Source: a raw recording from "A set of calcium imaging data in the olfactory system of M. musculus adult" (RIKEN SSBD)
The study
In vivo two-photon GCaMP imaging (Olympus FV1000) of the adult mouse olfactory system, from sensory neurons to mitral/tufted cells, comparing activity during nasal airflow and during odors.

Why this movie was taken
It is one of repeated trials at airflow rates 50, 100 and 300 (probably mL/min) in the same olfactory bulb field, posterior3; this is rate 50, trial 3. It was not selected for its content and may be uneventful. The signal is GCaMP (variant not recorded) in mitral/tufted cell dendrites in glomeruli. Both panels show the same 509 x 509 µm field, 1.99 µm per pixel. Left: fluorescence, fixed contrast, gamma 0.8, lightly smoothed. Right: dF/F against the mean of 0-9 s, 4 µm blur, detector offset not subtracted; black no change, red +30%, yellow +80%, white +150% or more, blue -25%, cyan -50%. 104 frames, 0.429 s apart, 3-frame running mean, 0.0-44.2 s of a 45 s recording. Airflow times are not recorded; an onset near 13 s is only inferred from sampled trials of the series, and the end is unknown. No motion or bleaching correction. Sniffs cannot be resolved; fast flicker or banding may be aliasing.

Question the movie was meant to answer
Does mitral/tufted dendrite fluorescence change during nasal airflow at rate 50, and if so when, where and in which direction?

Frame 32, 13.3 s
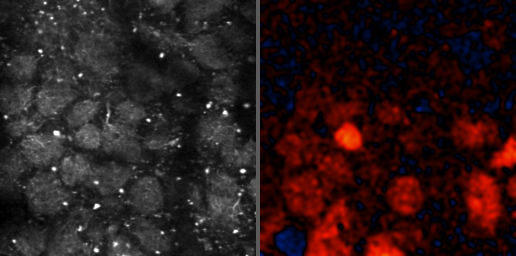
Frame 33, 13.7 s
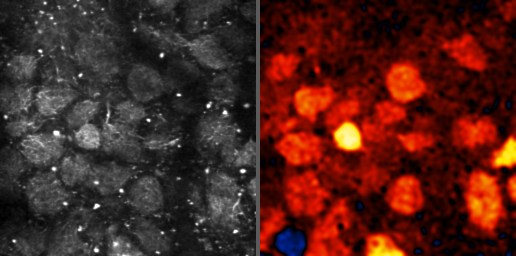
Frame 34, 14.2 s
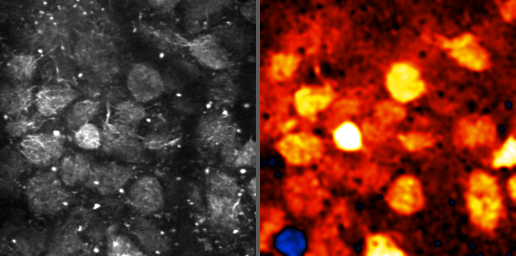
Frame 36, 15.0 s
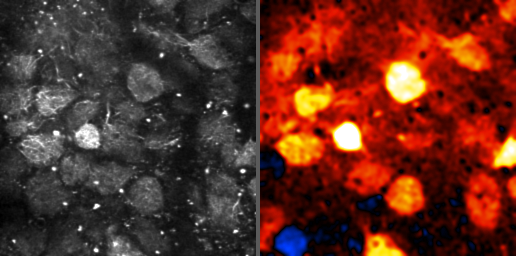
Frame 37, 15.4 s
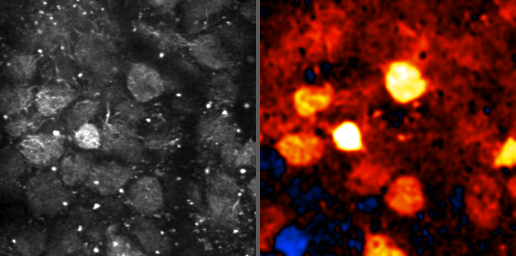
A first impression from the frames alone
One glomerulus is suppressed from response onset, holds a flat floor, then overshoots. In the frames it falls from about -6% to -20% while its neighbours rise, stays near that floor for roughly ten seconds, recovers between about 24 and 28 s, then reaches about +20% near 30 s before falling back. It swung clearly before the flow, so it had ongoing activity to lose. The flat floor could mean its firing was nearly silenced. This glomerulus is dim and the detector offset is not subtracted, so the true fractional fall is probably larger. Fall, floor and rebound together suggest active inhibition followed by post-inhibitory excitation, but lost sensory drive remains possible.

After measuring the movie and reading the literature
Nasal airflow reliably quiets one spontaneously active glomerulus
In a living mouse, one small unit of the olfactory bulb whose activity normally wanders up and down goes dim and almost motionless for about ten seconds at the inferred start of nasal airflow, in all six recordings examined, while many of its neighbours brighten first.

Not tested: sensory axons, blocked inhibition, spikes, and a trial without airflow. The mechanism is therefore open, and the claim covers one glomerulus in one field.

Before the inferred airflow, this lower-left glomerulus is among the liveliest places in the field: its fluorescence wanders with an SD of 4-7% in 5-s windows, against 1.3-1.6% in a typical patch. As the field lights up near 13-14 s, it falls. In the main movie it loses 31% of display-linear brightness. The loss fills the glomerulus and ends at its outline, so motion or diffuse darkening explain it poorly. The running mean and display scaling act on baseline and floor alike; they could change percentages and onset by a frame, not create the suppression.

The stillness is the strongest evidence. In 6 of 6 movies the SD at 17-22 s (0.4-1.1%) is below every window of equal length before flow or after 28 s. The glomerulus stays below -20% for 9.4-12.4 s. Ongoing activity is strongly reduced, perhaps nearly silenced (inferred). 

Several measurements limit this. Depth grows with flow rate (25-31%, 32-33%, 38%; rho -0.93, n = 6), which fails the reader's test of a fixed floor; only one 300 trial was seen. The floor climbs about 4% per 10 s in two rate-50 trials. In the main movie the signal was already at -8.4% a frame before the field rose, within its ordinary wandering. One other patch in the main movie also calmed about ninefold.

The overshoot is not secure. It ranks 53rd, 47th and 8th among patches in the three rate-50 trials, 12th and 5th at 100, and first at 300. The general late rise explains much of it at low flow. Post-inhibitory excitation is not demonstrated.

Why it goes quiet is inference. Inhibition from airflow-excited glomeruli (about 50%) fits the timing and the rate dependence, and spontaneous firing in rats survives nerve block (PMC3166066). Against it, the floor outlasts most neighbours' excitation. In mice, suppressed mitral/tufted responses to odor usually came with reduced glutamate input (PMC8059884), so reduced sensory drive stays at about 38%.

The record has no paper; Iwata et al. 2017, the probable source, could not be read and its Fig. 1E may plot this field. The nearest opened paper, PMC6597857, already shows suppression by clean air in single tufted and mitral cells. What is left as new is a whole glomerulus held quiet for about ten seconds at three flow rates. Imaging its sensory axons would decide the mechanism.

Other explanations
1. Reduced sensory drive (airflow removes ambient odor or directly lowers its sensory neurons' firing): about 38%, untested. For: PMC8059884 reports suppressed mitral/tufted calcium responses nearly always came with suppressed glutamate input; it too would deepen with flow rate and return slowly. Against: PMC3166066 (rat), and clean air changed group basal activity little in PMC13116878.
2. Motion or focus shift: under 3%. Slow drift, loss bounded by the glomerulus.
3. Neuropil or blood-flow darkening: under 5%. Brightness just outside is unchanged at the floor; subtracting the ring deepens the fall to -33 to -48%.
4. Processing: the display clip, 8-bit gray and 3-frame mean could not produce it. The ROI has no zero pixels and sits far above the dark vessel, and the running mean acts equally on baseline and floor. These can alter percentages, onset by about a frame, and hide a very brief initial rise.
5. Floor is indicator insensitivity at low calcium, with firing reduced rather than absent: about 25%, compatible with everything measured.
6. Overshoot is the general after-response or ordinary wandering: about 70%. Near the median patch in 2 of 6; pre-flow swings reach +9 to +18%.

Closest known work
PMC6597857 (opened): nearest. Two-photon GCaMP6f with artificial inhalation; clean air alone suppressed 21 of 231 superficial tufted and 2 of 89 mitral cells. Same: suppression of ongoing activity by odorless air. Left as new: a whole glomerulus held down for about 10 s, at three flow rates, with loss of fluctuation.
PMC8059884 (opened): odor-evoked glomerular suppression (pure suppression in 7.2% of glomerulus-odor pairs for glutamate), mostly matched by reduced input. Differs: odor.
PMC11908152 (opened): suppressed mitral/tufted glomeruli, deeper with stronger excitation elsewhere; attributed to inhibition. Differs: odor.
PMC3027679 (opened): rat, deodorized airflow on/off and rate; flow raised or synchronised firing. Differs: no sustained silencing in the passages read.
PMC13116878 (opened): stable glomerulus-specific basal activity, partly airflow-driven. Differs: no airflow-evoked silencing in the passages read.
PMC3166066 (opened): nerve block leaves spontaneous firing unchanged; mechanism only.

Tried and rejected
Anticorrelation with neighbours before flow, seen in the main movie, changed sign between trials. Time-constant fits of the fall were unstable (0.03 s to over 5000 s). A fixed floor across rates was not found: depth and absolute floor both scale with rate. A distinctive overshoot failed in 50_1 and 50_2. A fall strictly starting with the field response failed as a precise claim: in the main movie it was already -8.4% one frame earlier. The flat floor is not wholly unique: one other patch reaches a 9.3-fold SD drop in the main movie, which may be patch placement and was not followed up. Two other patches, (y 63, x 28) and (y 111, x 86), were suppressed by 14-20% at 50 and 100 but not at 300. Rate 100 trial 2 was not opened.

